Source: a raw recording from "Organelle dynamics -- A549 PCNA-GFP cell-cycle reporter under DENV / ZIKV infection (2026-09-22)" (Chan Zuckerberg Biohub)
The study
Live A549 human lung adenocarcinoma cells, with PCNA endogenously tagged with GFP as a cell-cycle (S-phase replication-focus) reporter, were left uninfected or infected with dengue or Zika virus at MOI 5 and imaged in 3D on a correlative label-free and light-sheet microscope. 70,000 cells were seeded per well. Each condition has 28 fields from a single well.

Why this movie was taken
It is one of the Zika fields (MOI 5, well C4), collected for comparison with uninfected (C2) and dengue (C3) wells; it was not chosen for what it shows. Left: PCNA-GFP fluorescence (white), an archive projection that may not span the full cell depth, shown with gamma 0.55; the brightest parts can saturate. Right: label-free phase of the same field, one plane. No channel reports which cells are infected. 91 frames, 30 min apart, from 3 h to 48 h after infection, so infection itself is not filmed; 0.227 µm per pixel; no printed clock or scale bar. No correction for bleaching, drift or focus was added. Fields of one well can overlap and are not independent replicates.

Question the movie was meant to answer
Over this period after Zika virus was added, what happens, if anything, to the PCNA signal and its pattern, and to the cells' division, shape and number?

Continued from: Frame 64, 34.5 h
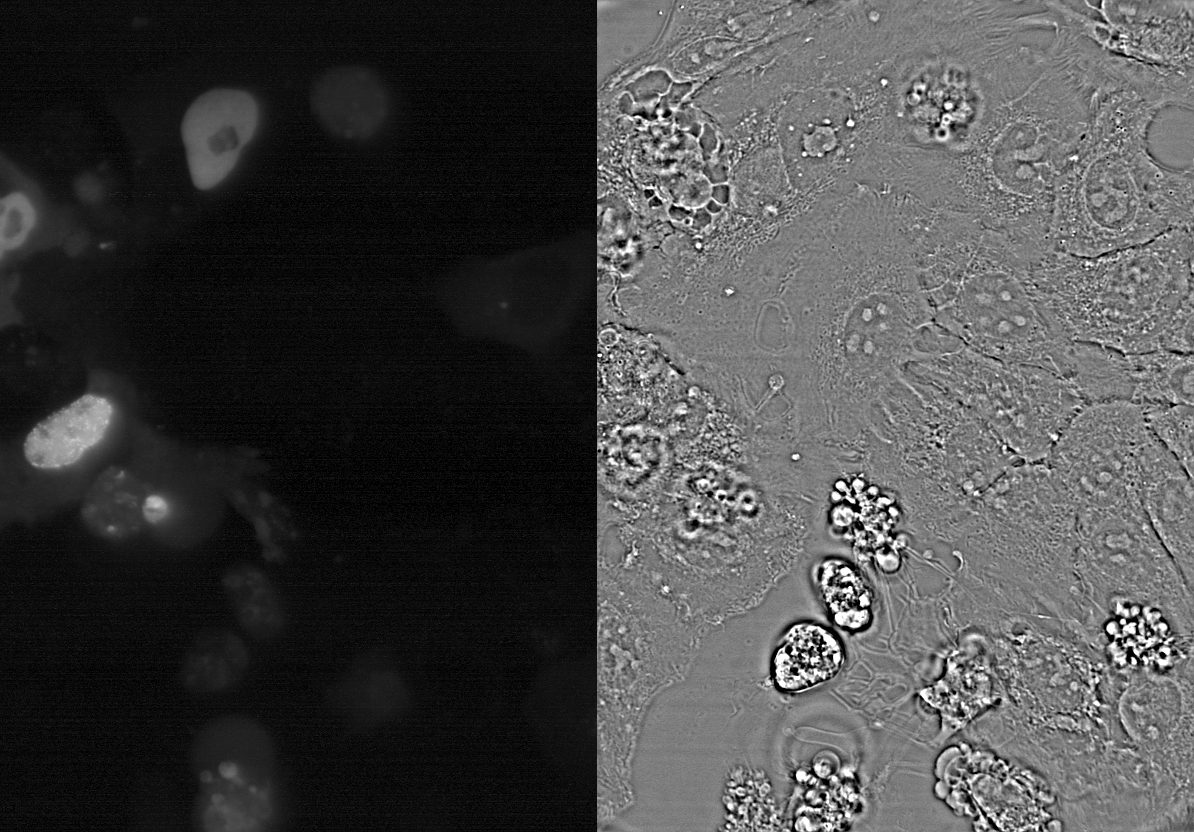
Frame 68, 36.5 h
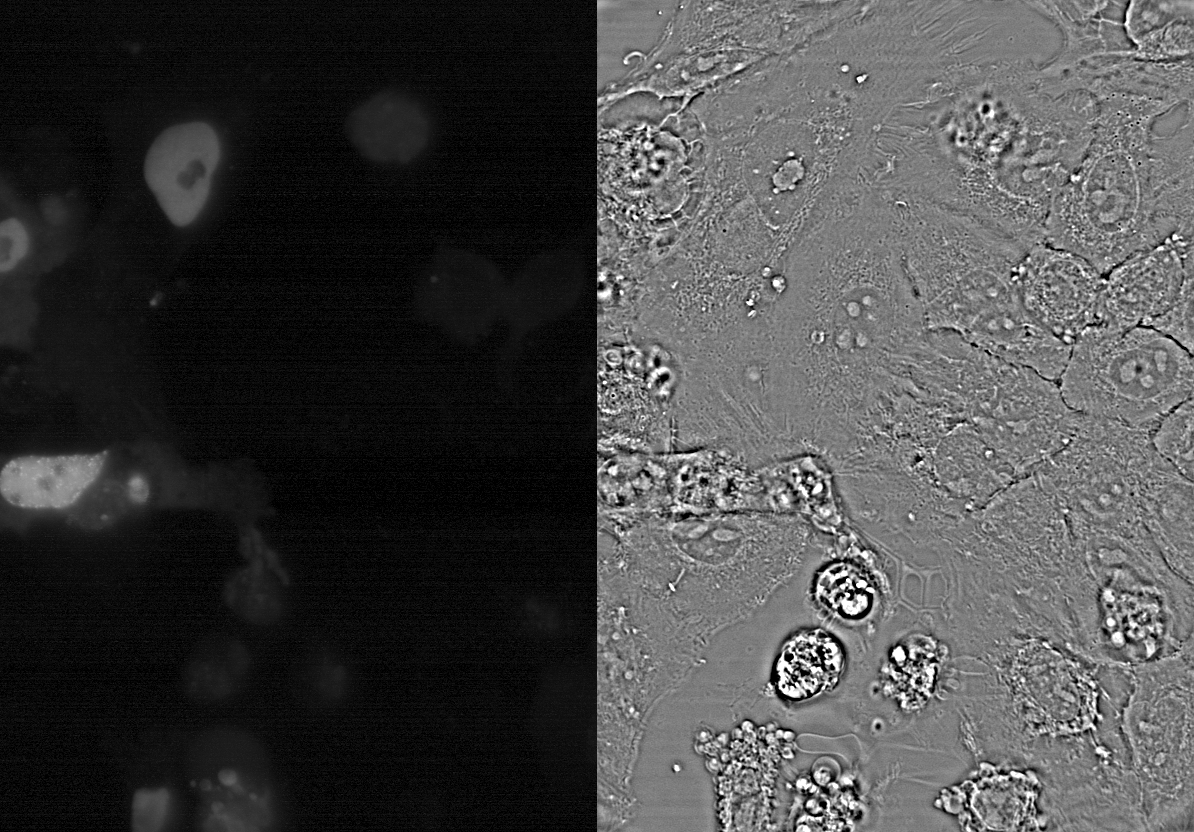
The long-lived sister is being drawn into a narrow cord while its nucleus keeps only traces of replication foci. Its sheet retracts between 36.0 and 36.5 h into a sharp-edged strand and flat neighbours occupy much of the vacated space; its nucleus tapers to a point, probably under tension. Sparse PCNA points still dot its rim 24.5 h after foci appeared, in an otherwise diffuse nucleus, with no division or nuclear fragmentation. Its PCNA-containing cytoplasm reaches over the adjacent rosette, and its dead sister's fragments travel with its nucleus, which favours engulfment over simple overlap, though adhesion remains possible.

Mitosis is still fast: a flat PCNA-dim cell on the right at 35.5 h is two blebbing daughters at 36.0 h, flattened by 36.5 h. Meanwhile the granular lower-right cell that contracted at 33.5 h, partly respread by 35.0 h, puts out a large clear bleb at 35.5 h and shrinks to a compact body, now probably dead; the coarse blebber below it persists. The upper-left cell's clear vacuoles mostly shrink or disappear, so this swelling also looks reversible and is weak evidence for terminal Zika damage. The upper nucleus stays diffuse.

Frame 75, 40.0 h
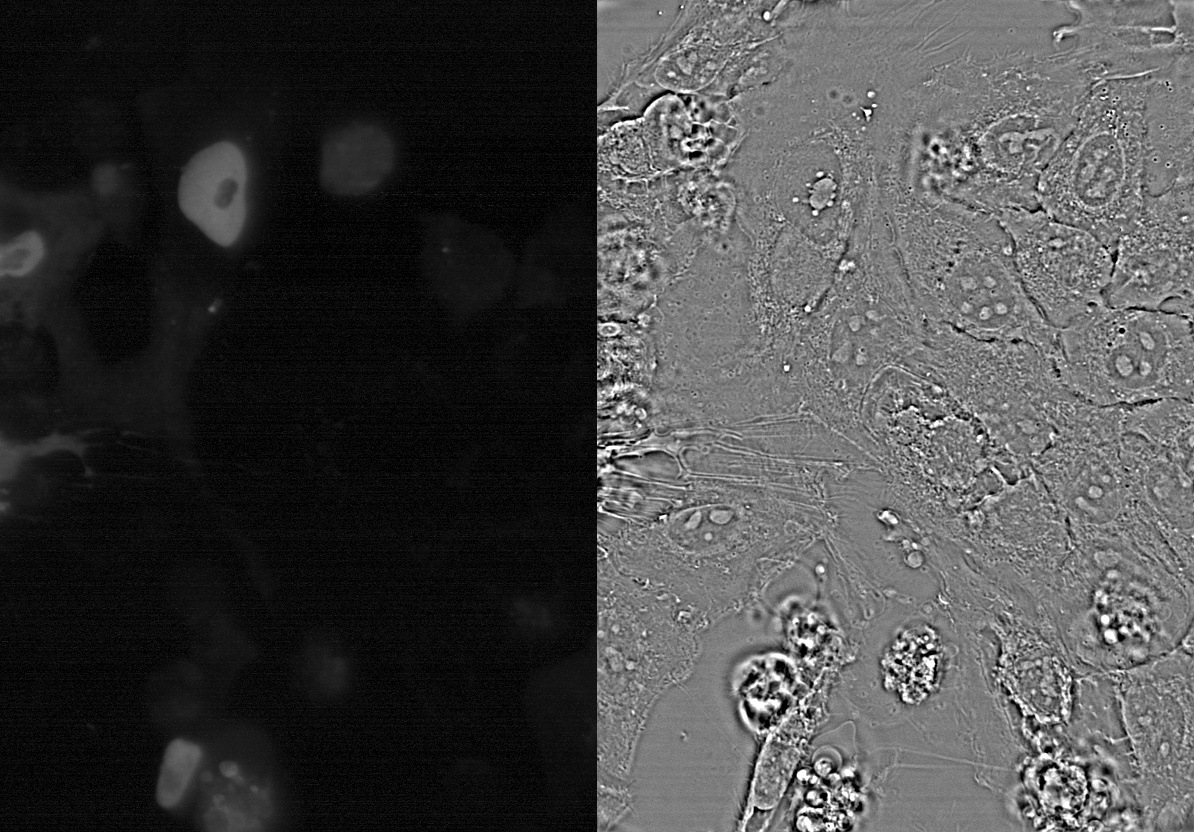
The long-lived sister finally pulls out of the field. The edge of its nucleus stays at the left border through 39.5 h, bright and mostly diffuse with at most a few fine PCNA points, 27.5 h after foci appeared; the view is too partial to stage it. By 40.0 h it has withdrawn abruptly, leaving taut retraction fibres and a strip of PCNA-containing cytoplasm. Rapid contraction could mean migration, mitotic rounding or death. It had been hauling the adjoining rosette and its dead sister's remains, still a pale speckled body with one bright globe, showing strong attachment and perhaps uptake.

At lower right, the long-blebbing cell thickens and rounds from 37.0 h and is a blebbed clump by 40.0 h, while its granular neighbour shrinks. At the lower gap, however, a heavily blebbed cell with diffuse nuclear PCNA smooths by 37.5 h and elongates into a spindle, another case where blebbing reverses. The upper nucleus stays diffuse, and no new division is clear.

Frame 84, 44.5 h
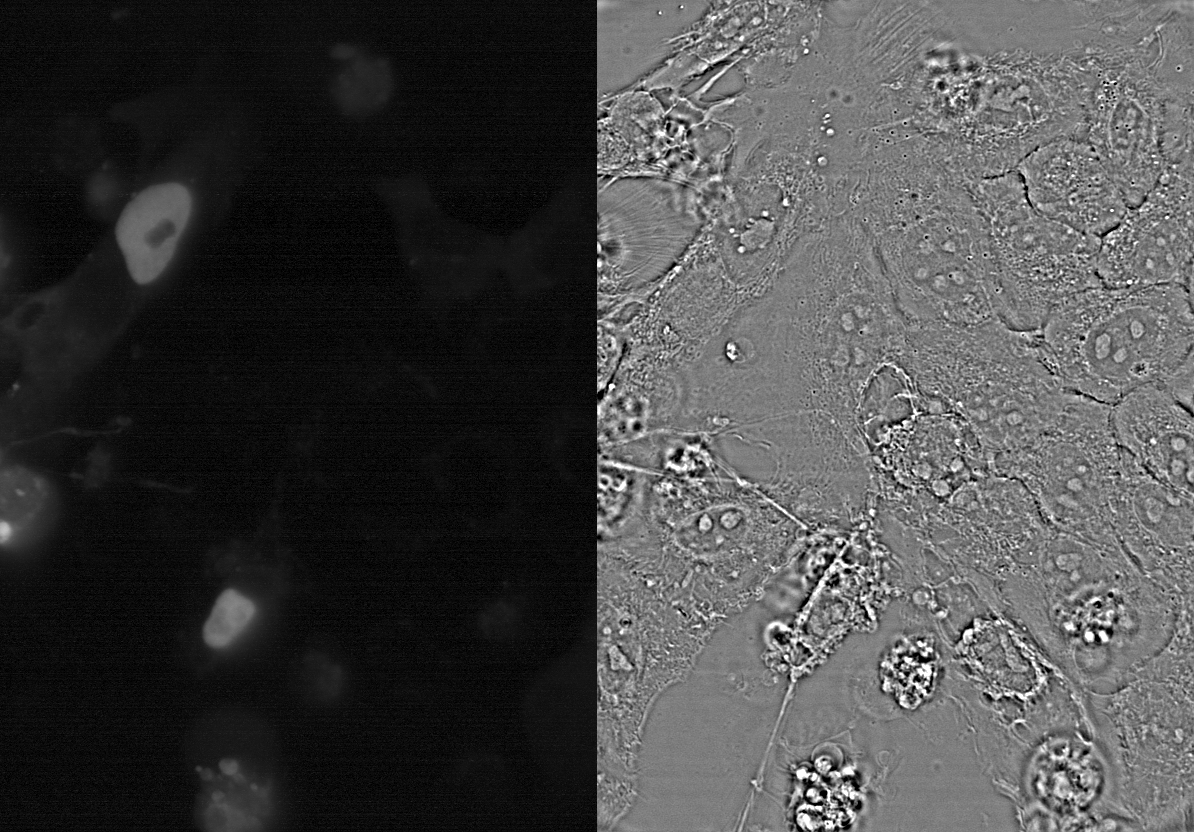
Mitosis still completes quickly at 41 h. A PCNA-dim cell at upper right is a smooth sphere at 41.0–41.5 h, then angular, spreading cells at 42.0 h that flatten by 43.0 h, probably daughters.

PCNA-rich material returns at the left edge. Until 43.5 h it is a smooth, evenly filled wedge with a bright patch at the border, which fits the cytoplasm of the long-lived sister, still spread. By 44.0–44.5 h the wedge has gone and a rounded, pale body with small PCNA specks and one intense globe lies there. It closely resembles the dead sister's corpse as last seen at 39 h, so it is most likely that corpse carried back into view; a new death of the survivor is possible but not shown. Above it, another PCNA-positive cell contracts between 44.0 and 44.5 h, leaving a fan of retraction fibres; mitotic rounding or early death would both fit.

The spindle cell at the lower gap hauls itself upward among corpses, its rear stretched into a tether. Its nucleus becomes compact but unfragmented, and PCNA stays diffuse. The upper nucleus also remains diffuse and undivided, consistent with prolonged G1, G2 or arrest.

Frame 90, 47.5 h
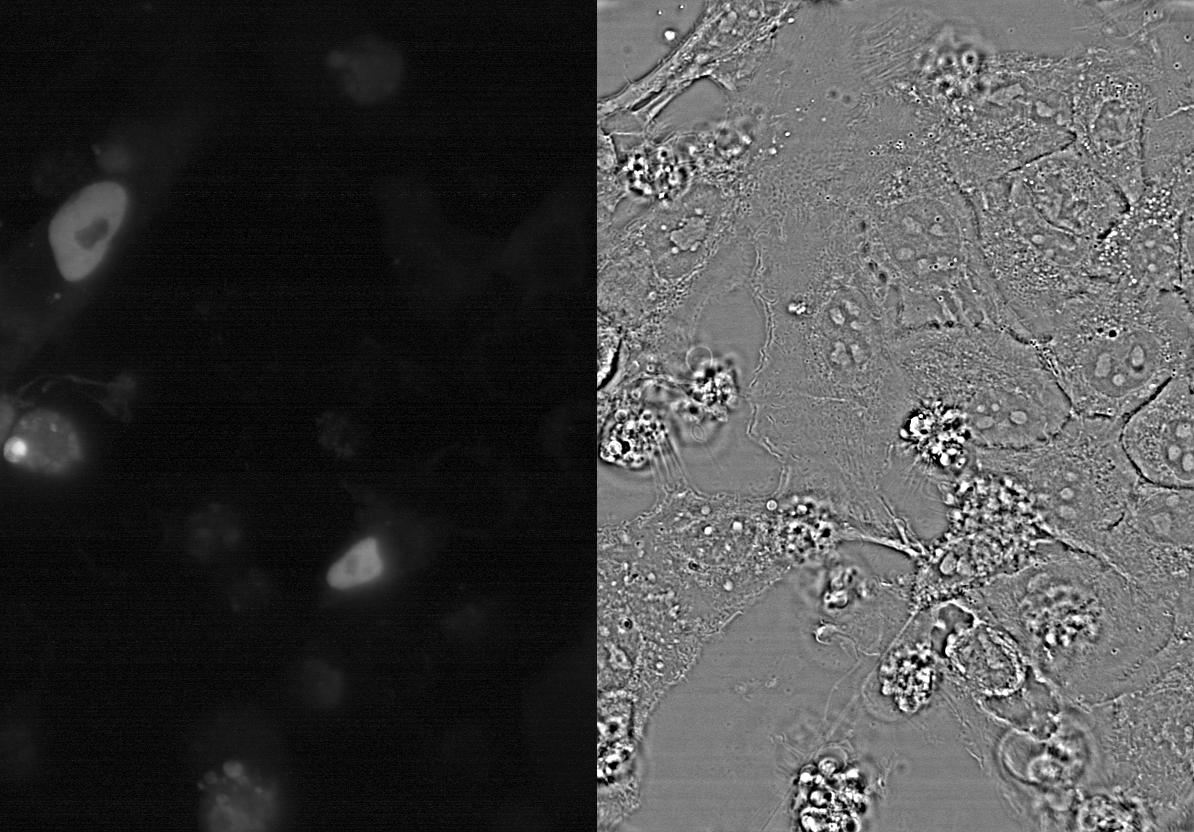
Death continues to thin this field as the observation nears its end. The granular, PCNA-dim cell in the middle holds large clear spaces along its margin through 46.5 h, then collapses into a rosette by 47.0 h with faint PCNA speckles. Vacuolation precedes death here, but its reversal in other cells keeps it a poor predictor. The granular upper-left cell also becomes a rosette by about 46 h.

At the left edge the compact, refractile body with specks and one intense PCNA globe now comes fully into view and still matches the dead sister's corpse, so the long-lived sister's own fate is unknown. The contracted cell above it leaves view unresolved.

The lower-gap cell pulls free of several corpses and crawls toward the intact sheet on taut tethers, its PCNA still diffuse and its cytoplasm coarsely beaded by 47.5 h. The upper nucleus also stays diffuse and undivided. No mitosis is clear, yet many neighbours remain spread with distinct nucleoli. Infection of the dying cells is still unmarked.

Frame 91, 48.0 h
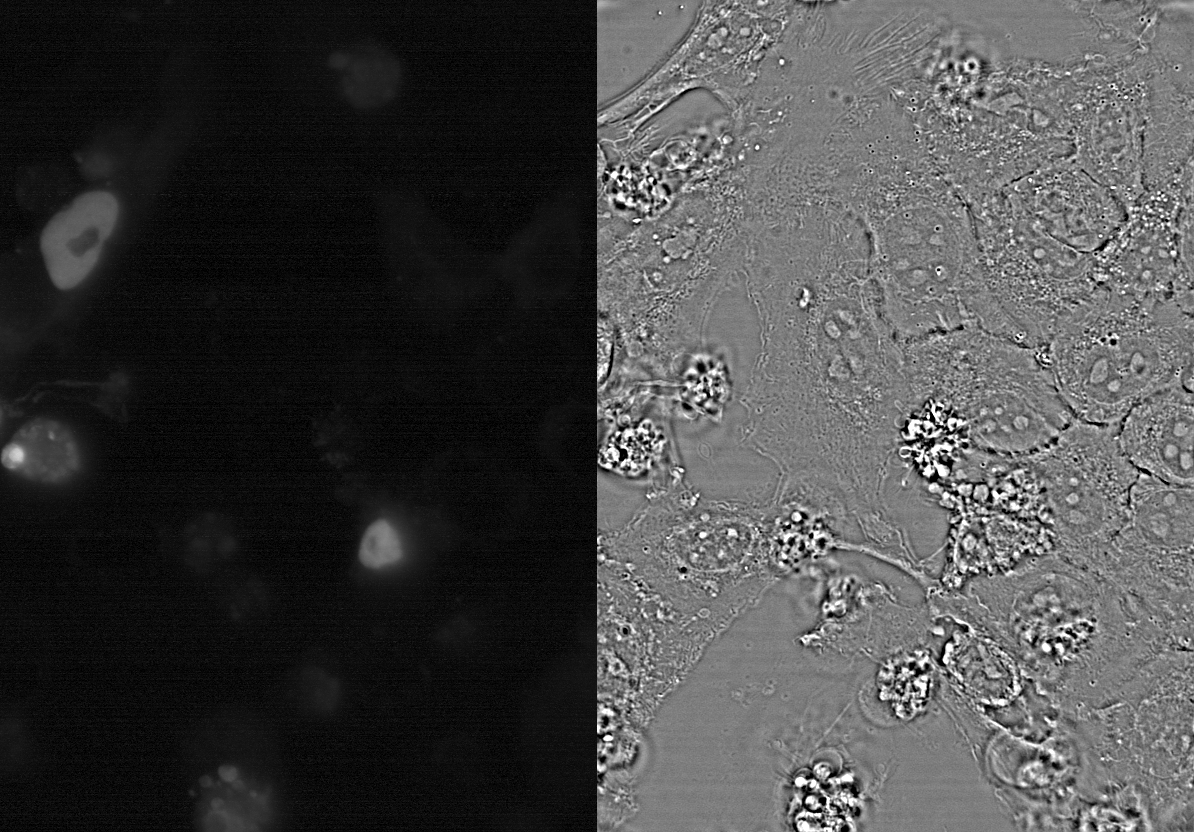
The lower-gap cell hauls its nucleus farther toward the intact sheet, still alive but under strain. Its rear draws in, and the nucleus shortens from a wedge to a compact, rounded form, as expected when rear tension eases. PCNA stays diffuse with no fragmentation, although the cytoplasm looks more coarsely beaded, so renewed blebbing or early death remains possible.

The body at the left edge, most likely the dead sister's corpse, keeps its intense globe and mottled PCNA, and the middle rosette holds only faint specks. The upper nucleus ends diffuse and undivided; a nucleus in the uninfected well also stays diffuse for 45 h, so this need not be viral. The flat cell beside it seems to spread into the adjoining gap. No new death or mitosis is clear.

Over 48 h, PCNA-positive cells here showed normal cycling, S phase that ended early or ran long, persistent diffuse signal and death, while many PCNA-dim neighbours divided quickly or stayed spread. That fits uneven infection or uneven sensitivity, but infection is unmarked in every cell.

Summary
PCNA clamps gather at replication sites in S phase, spread diffusely through the nucleus in G1 and G2, and fill the cell when the envelope breaks down at mitosis. Early on, the A549 cells ran this cycle normally. The central cell lost its replication foci by 4.0–4.5 h, divided by 5.5 h, and its daughters rebuilt nuclei and entered S phase at 12.0–12.5 h. Until 22 h I saw divisions but no clear death. From 22.5 h cells contracted, blebbed and became compact rosettes, in bursts that continued to about 47 h. One daughter lost its foci after about 6 h, without reaching a late-S pattern, and fragmented its nucleus at 22.5 h. Its sister kept dense foci to about 30 h, then only sparse points in a mostly diffuse nucleus, and left the field without visibly dividing; its fate is unknown. One upper nucleus stayed diffuse and undivided throughout. PCNA-dim cells both divided, as late as about 42 h, and died. By 48 h many corpses lay among a sheet of spread, living cells.

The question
The movie answers this partly. Normal PCNA cycling (3.0–14.5 h) gave way in single cells to foci that ended early (18–19.5 h) or ran long (beyond about 30 h), and to clumped PCNA in dying cells. Mitoses stayed fast, so there was no general block. Death removed many cells while division added others; I did not count them, and cells crossed the field edges, so net change is unknown.

Three uninfected fields give a yardstick. S-phase foci there lasted about 13–17.5 h in five nuclei followed from start to finish and ended in large clusters, so only the two sisters clearly departed from normal. A nucleus that stayed diffuse for 45 h, long-lasting blebbed or granular cells and clear droplets also occurred there, so these are not signs of Zika. In frames sampled every 1.5–3 h, those fields grew denser and showed none of the lasting clusters of rosettes seen here, whereas another field of this Zika well gained rosettes from about 24 h. The deaths therefore probably go with Zika exposure, but each condition is one well, its fields are not independent, and infection is unmarked.

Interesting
1. Sister cells diverged: one shed its foci after about 6 h and died, while the other passed 18 h without forming late-S clusters. Both fit disturbed replication, from unequal infection or replication stress. In neural progenitors Zika causes accumulating DNA damage (PMC9093132); whether it does so here is a guess. Envelope or dsRNA staining after imaging, with γH2AX and an EdU pulse, would show infection, damage and whether the foci still synthesise DNA.

2. Blebbing and large clear spaces sometimes reversed (about 32, 36 and 37.5 h), so neither reliably predicts death. Recovery is fairly certain for blebbing, less so for vacuoles, some of which may be gaps in thin cell sheets. A live caspase-3 reporter with ER and dextran markers would separate recovery, ER swelling and macropinocytosis.

3. Several deaths clustered in time and among neighbours, and the long-lived sister carried its dead sister's remains for hours. Local viral spread, bystander signalling or engulfment are possible. Clustering is suggestive only. Test spatial statistics across wells, caspase or interferon-receptor inhibition, and 3D membrane labelling for uptake.

